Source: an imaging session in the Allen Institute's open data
# Deep neurons of visual cortex signal a change, then fall quiet when the mouse brakes

This mouse ran at about 40 cm/s through most of a visual task, and it stopped running in order to lick. It braked every six seconds or so, more than 350 times, mostly when nothing had changed. That habit exposed two things about the deep excitatory neurons of its primary visual cortex.

First, the neurons signalled a new picture just as strongly on trials scored as failures as on rewarded ones. On most failures during running, the mouse did brake, and simply reached the spout too late. Second, braking was accompanied by a hush across the population. For about a second the cells lost nearly three-quarters of their activity, and they also fell quiet when the screen was blank. Alongside both effects, a small group of neurons worked in counterphase to the rest, firing between pictures and supplying most of the activity when there was nothing to see.

## The circuit and the experiment

The cells lay 375 µm below the surface, a depth that corresponds roughly to upper layer 5. Layer 5 is a main output of the cortex. Its pyramidal neurons combine visual input with feedback from other areas, and project to the striatum, thalamus, superior colliculus and other parts of the cortex. They are well placed to turn something seen into something done.

The Allen Institute imaged a patch about 400 by 350 µm for 75 minutes, in a four-month-old male whose excitatory neurons made the calcium indicator GCaMP6f. The patch held 224 cells once likely duplicates were set aside, though some may be dendrites. "Activity" here means the summed size of calcium events, which reflect bursts better than single spikes. A cell counts as "active" on a flash if it had an event 50 to 350 ms after the picture appeared.

For an hour, one of eight photographs flashed for 250 ms every 750 ms. It repeated several times and then changed, and a lick 150 to 750 ms after the change earned water. A premature lick postponed the change. There were 240 changes, five of them with free water, and 163 flashes were omitted. The mouse knew the pictures from twelve earlier sessions but had never met an omission. Five minutes of grey screen came before and after the task, and a short film closed the session. All measurements below come from this one mouse on this one day.

## A new picture recruits more cells, for one flash only

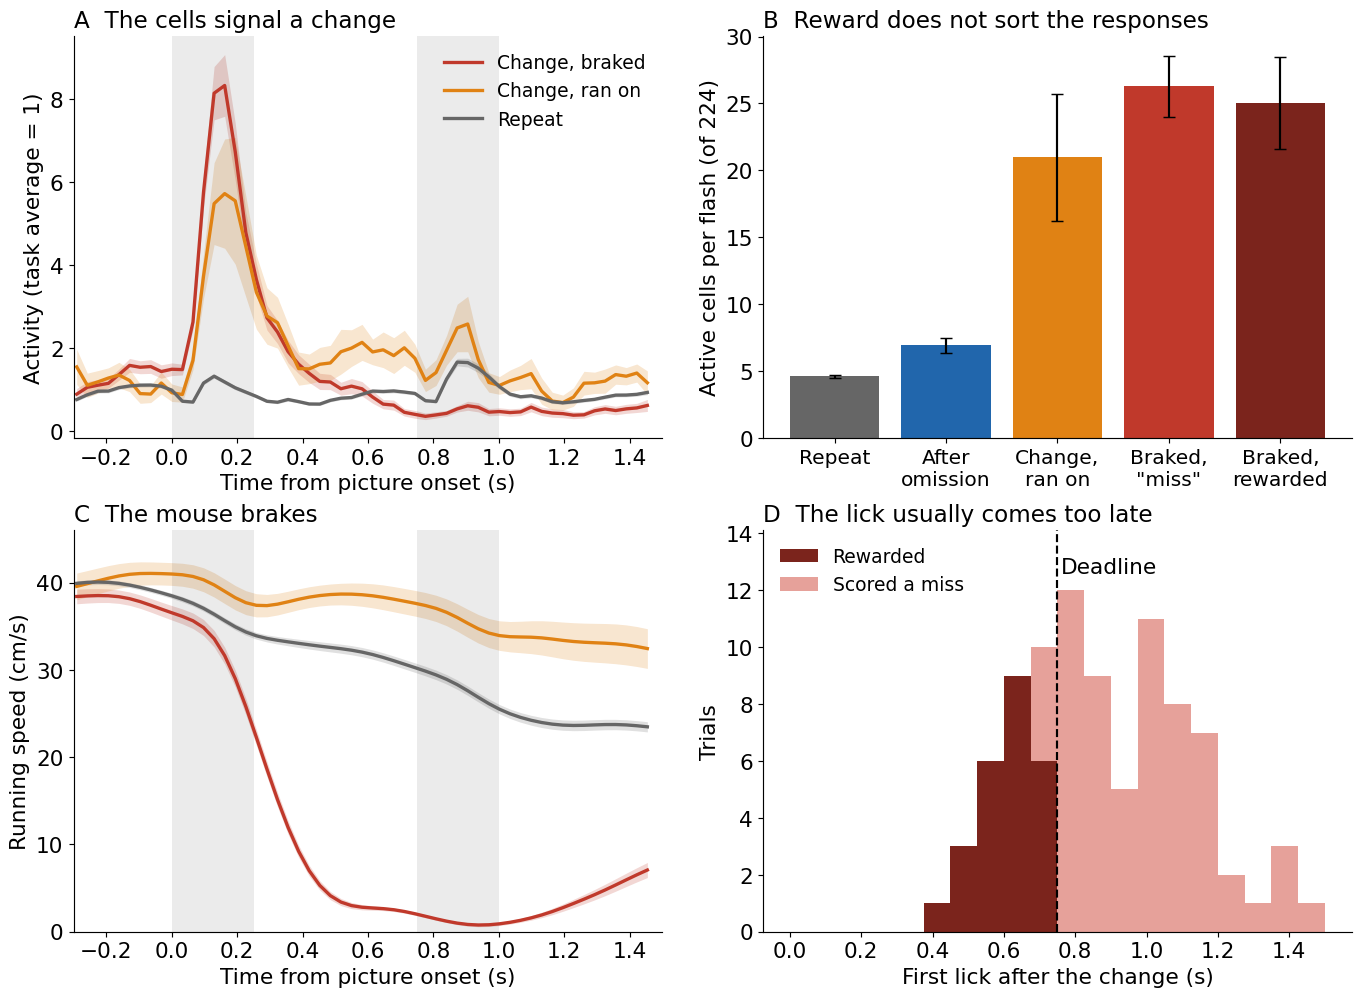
The cells began to respond about 65 ms after a picture appeared (panel A; grey bars mark pictures, and the figure shows trials on which the mouse was running). Over the whole task, a repeated picture activated about 5 cells and a changed one about 20. Total activity rose 3.2-fold, or 2.2-fold in fluorescence, which also captures weaker responses. The gain came from recruitment, since each active cell responded no more strongly than on a repeat. In all, 133 cells responded significantly more to changes, and none significantly less. The advantage held for all eight pictures.

One presentation was enough to remove it. On the 29 changes that the mouse ran straight through, the mean count of active cells went from 6.4 before the change to 21.0 at the change, and back to 6.5 on the next flash. Neither stopping nor drinking can explain that return.

The probable mechanism is adaptation specific to the picture. Synapses that have just carried one picture would be weakened, while a new picture arrives through rested ones and lifts more cells over threshold. A model with depressing synapses reproduces both neural responses and mouse errors in this task (Hu and colleagues, 2021, PLoS Computational Biology). The adaptation seen here could be inherited from earlier stages of the pathway.

## The cells signal changes that the score counts as misses

By the official score the mouse did poorly, catching 69 of 235 changes, or 29%. Its legs reported far more. When running faster than 20 cm/s, with no lick in the previous three seconds, it braked to less than half speed after 79% of 136 changes, against 20% of repeats. The cortical response to a change separated from that to a repeat within 65 to 100 ms. Running speed separated at about 190 ms (panel C). The first lick came at a median of 860 ms, after the deadline (panel D). Of 108 misses during running, 79 contained a brake, and 63 of those ended in a late lick.

The neurons made no distinction by reward. Rewarded changes recruited 25 cells, and misses with a brake recruited 26 (panel B). Their signal came about a tenth of a second before the movement, early enough to contribute to it.

Three results argue that this patch does not dictate the choice. First, changes that the mouse ran through still recruited many cells: a median of 13, with two huge responses lifting the mean to 21. Early activity was about 1.5 times larger before a brake, but the difference was small and uncertain in fluorescence, so that link is tentative. Second, needless brakes on repeated pictures had no extra activity behind them: 4.7 active cells, against 4.6 when the mouse ran on.

The third result comes from omissions. In the same running conditions the mouse ignored the missing picture, braking on 2 of 29 occasions, but braked on 20 of 34 when the same picture came back. Other mice make this error too, and Hu and colleagues attribute it to synapses recovering during the longer pause. Yet these cells recovered very little. The returning picture recruited 7 cells, about half as many as a typical real change that the mouse ran through. A single threshold on this population is unlikely to explain both behaviours. Other neurons may recover faster, or the broken rhythm may lower the animal's criterion.

## Braking hushes the population

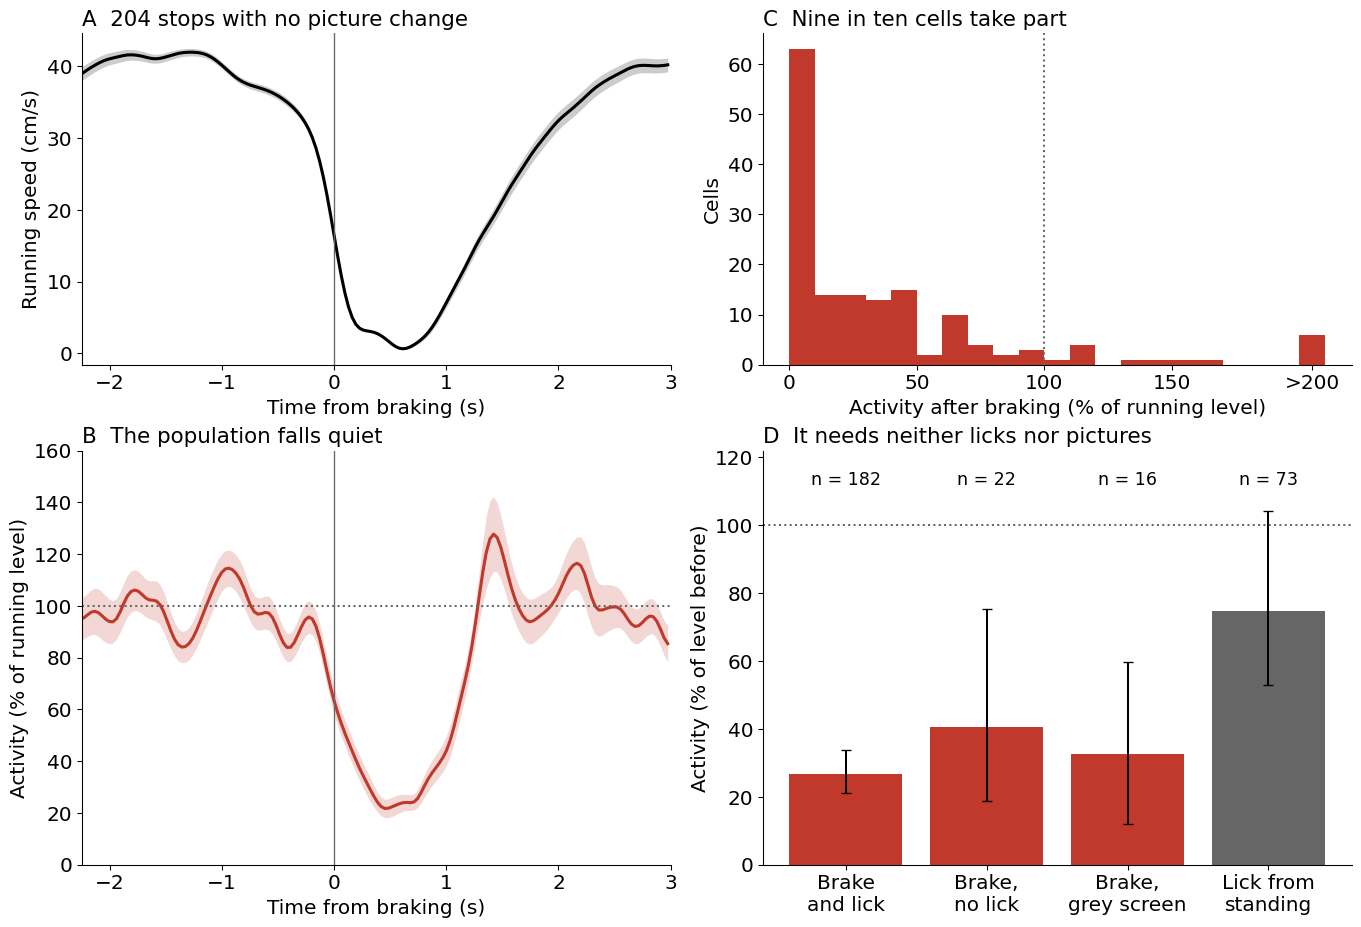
The mouse made 204 sharp stops with no picture change nearby. From 0.15 to 0.9 s after the speed collapsed, activity was 72% below its running level (95% interval, 65 to 78%). The fall began as the wheel slowed, about half a second before the typical first lick, and was over by 1.3 s (panels A and B). Of 155 cells active enough to judge, 140 declined and 119 lost more than half their activity (panel C). Changes that happened to arrive just after a brake recruited only 6.5 cells, against 26 during running.

The hush needed neither licking nor pictures (panel D, with 95% intervals). Activity fell by about 60% in 22 stops without a detected lick. It fell by 67% in 16 stops in front of the grey screen, or 55% counting two more from the unsettled first minute of imaging. Nor was it simply the level that goes with standing. In 31 longer, unrewarded stops, activity fell by 69% and then returned to about the running level or above while the mouse was still stationary. When a stop did bring water, the cells stayed about 70% down for more than two seconds of drinking.

Brain movement is the serious rival. Braking shifted the tissue sideways by about 3.7 µm, in step with the hush, and larger shifts went with slightly deeper hushes. Three observations weigh against a loss of focus. The typical cell's raw brightness changed by only 1.5%. The surrounding mesh of axons and dendrites, whose diffuse signal should tolerate small focus shifts, also lost 60% of its response to pictures. And licking from a standstill shifted the tissue almost as far, 3.4 µm, with no reliable change in activity. The eye stayed open during stops, and gaze barely moved. Movement in depth was not measured, so a contribution from it remains possible.

The cause of the hush is a guess. Other work shows that cholinergic axons in visual cortex signal whether a mouse is running, and that activating them strengthens responses in layer 5 (Yogesh and Keller, 2024, eLife). Abrupt withdrawal of such support could leave inhibition briefly dominant. An inhibitory signal tied to the stop command, or to turning towards the spout, would fit as well. The persistence during drinking favours some role for what the animal is attending to or doing.

## The change signal depends on the animal's state

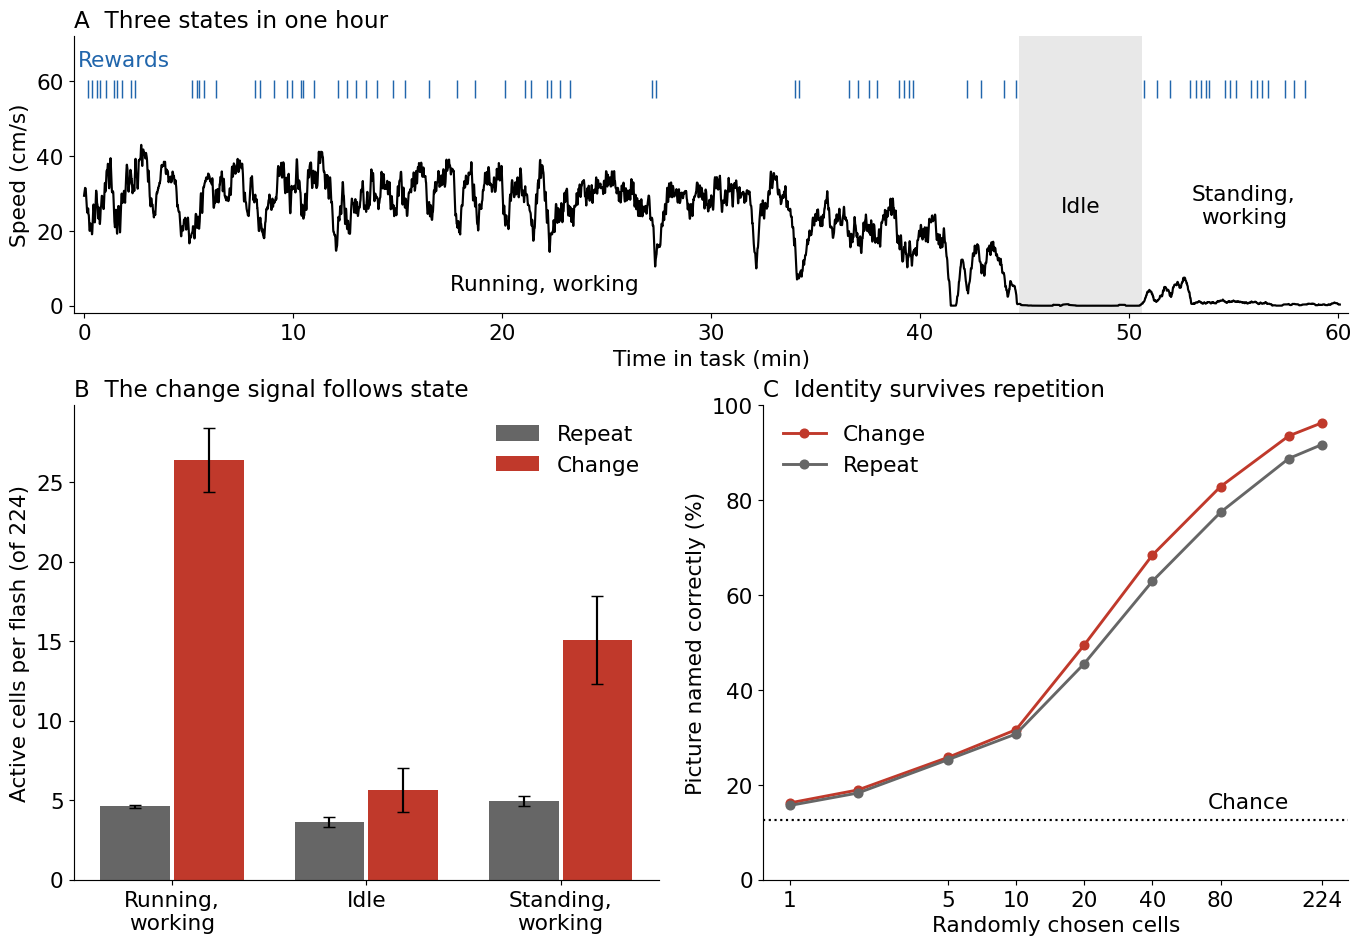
After 45 minutes the mouse stopped running and, apart from one spell of fruitless licking, idled for six minutes. Its pupil was 20% narrower, and it caught none of 28 changes. Then it resumed work, mostly standing still, and caught 18 of 29 (panel A). With no need to brake, it licked in about 480 ms and earned its best score.

A change recruited 26 cells during running, 5.6 during idling and 15 during standing work (panel B). Repeats recruited 4.6, 3.7 and 5.0. In the idle mouse, the number of cells recruited no longer reliably told a change from a repeat. The recovery afterwards argues against a fading recording, and it held on trials with no lick during the response. The surrounding mesh, which includes the cells' own branches, still responded twice as much to changes as to repeats during idling, although both responses were small. A weak change signal thus seems to have survived without driving many cells to burst.

With the same repeated pictures on screen, the population was 2.1 times as active during steady running as during quiet standing. Between 30 and 40 cells were significantly more active during running, and 5 less. In fluorescence responses to the flashes, the counts were 97 and 7. Because the standing came late in the session, much of it while idling, time and arousal may account for part of this. On the grey screen, running brought no such increase.

A modest shift in excitability would explain why changes are so sensitive to state. If a new picture brings many cells close to their burst threshold, a little extra drive from arousal will recruit a large number of them. This rests on a single idle spell, in which engagement and arousal cannot be separated.

## One cell in eight fires between the pictures

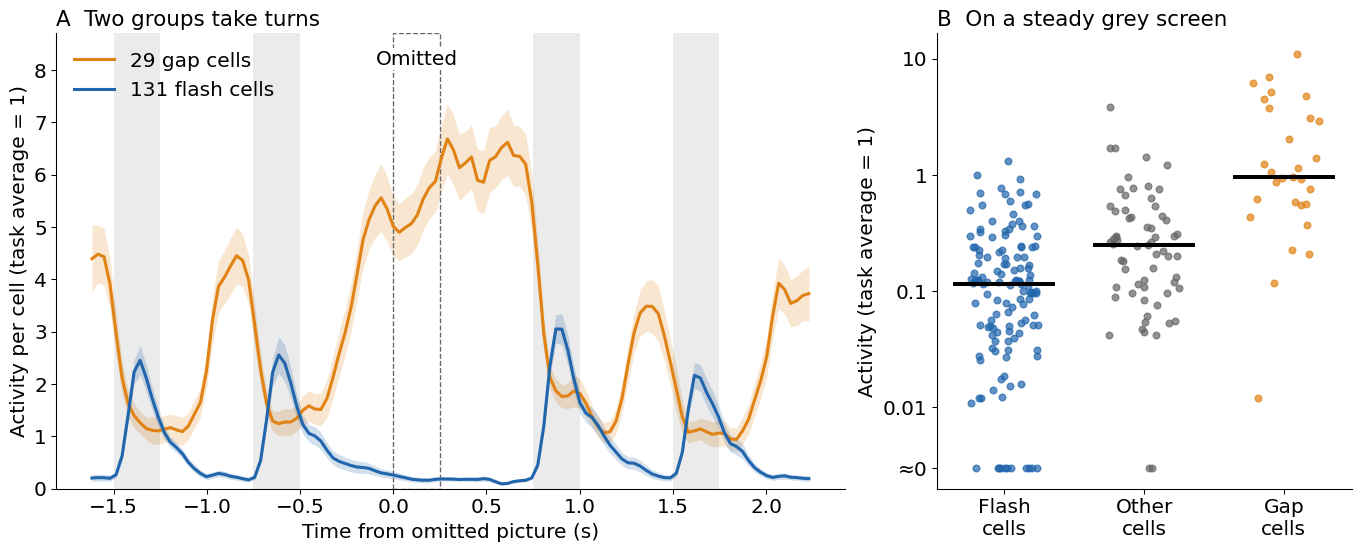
Most cells, 131 of 224, were significantly more active during a picture than late in the grey gap after it. These can be called flash cells. Another 29, the gap cells, did the opposite (panel A). The groups are the ends of a continuum, but each cell's position on it was stable, with a correlation of 0.84 between independent halves of the trials.

Gap cells began to climb about 200 ms after a picture vanished, peaked just before the next, and were cut off when it arrived. The median gap cell was 2.8 times as active in the gap as during the picture. The group average swung about fivefold, with two cells supplying two-fifths of its gap activity. The rhythm persisted when the mouse stood still. Gap cells also had slower calcium transients, which took 0.39 s to fall by half against 0.19 s in flash cells. This suggests longer bursts or different calcium handling. Their cell bodies were not reliably larger, and the two groups were intermingled.

When a picture was omitted, the group stayed on until the next one, about 22% above its level at the end of an ordinary gap. The median gap cell did not rise, and only five cells in the whole population rose significantly. On this first day of omissions, these cells produced no broad surprise signal.

The pattern resembles that of VIP inhibitory neurons in the upper layers, which ramp up between familiar pictures and through omissions. Such ramps were rare among excitatory cells there (Garrett and colleagues, 2020, eLife). Repeated pictures pushed gap cells down to about 40% of their activity on a steady grey screen, and in the gaps they overshot to about twice that grey-screen level. A changed picture, however, drove them nearly three times as hard as a repeat. A ramp can look like anticipation, but in 24 of the 29 cells, gap activity depended on which picture was being repeated, which a pure timer would not predict. Rebound from inhibition is one guess, although the most suppressive pictures did not produce the largest overshoots. A delayed response to the picture would also fit.

## With nothing to see, the gap cells dominate

On the steady grey screen the population was about half as active as during the task. Gap cells, 13% of the population, produced 56% of that activity. Their share was 70% before the task, when the mouse ran, and 50% afterwards, when it stood. The median gap cell was eight times as active as the median flash cell (panel B above).

Spontaneous activity showed little trace of the eight well-learned pictures. Among 71 clearly tuned flash cells, pairs that preferred the same picture were no more correlated on the grey screen than pairs that preferred different ones (0.069 against 0.066). Pairs that fluctuated together during the task had only a weak tendency to do so without a stimulus (a correlation of 0.1 to 0.35, depending on the measure). Eight minutes of sparse activity could hide rare replay. The cells that fired most on their own tended to be those that repeated pictures suppressed, partly because suppression can only be seen in a cell that fires. Gap cells may rest near threshold, while flash cells rest far below it and need specific excitation.

Three cells were an unexplained exception. They were intensely active in the first minute of imaging, with fluorescence 41 to 76% above baseline on average, and subsided by about 80 s. No minute of the task or film drove them to much more than a tenth of that. They may have reacted to the start of scanning, through its sound or the laser itself. The opening two minutes are left out of this section's other numbers.

## Tens of cells identify the picture, and a plain sum detects the change

Adaptation removed most of the large events but little of the information. In all, 157 cells distinguished among the pictures. A linear readout of fluorescence, tested on trials it had not seen, named the picture on 96% of changes and 92% of repeats, where chance is 12.5% (panel C of the figure on states). Twenty random cells gave about 50% on changes, and eighty gave 83%. The ten most informative cells gave 80% by themselves, yet the rest gave 90% without them. The surrounding mesh was nearly as informative as the cells, but removing its signal barely lowered their score. Accuracy on repeats was 98% during running, 85% in the braking hush and 74% during idling. Weak signals mattered here, since calcium events alone gave 74% on repeats and about 50% in the quiet states.

Detecting a change required no such selective wiring. During running, the summed activity of all cells ranked a change above a repeat in about 91% of pairings, where chance is 50%. That was nearly as good as a readout with individually fitted weights. Twenty random cells reached 78%. The same sum told the moment after a brake from running in 87% of pairings, or 68% with twenty cells.

The layer therefore seems to carry two messages. Which cells respond says what the picture is, and many neurons share this information. How many respond says that the picture is new, and any target that pools the population could read it. The second message is the more fragile. It shrank about fourfold just after a brake and almost fivefold when the mouse idled, so a target reading it would also need to know what the animal was doing. Whether the striatum or colliculus uses this burst to stop the legs is beyond what one recording can show.

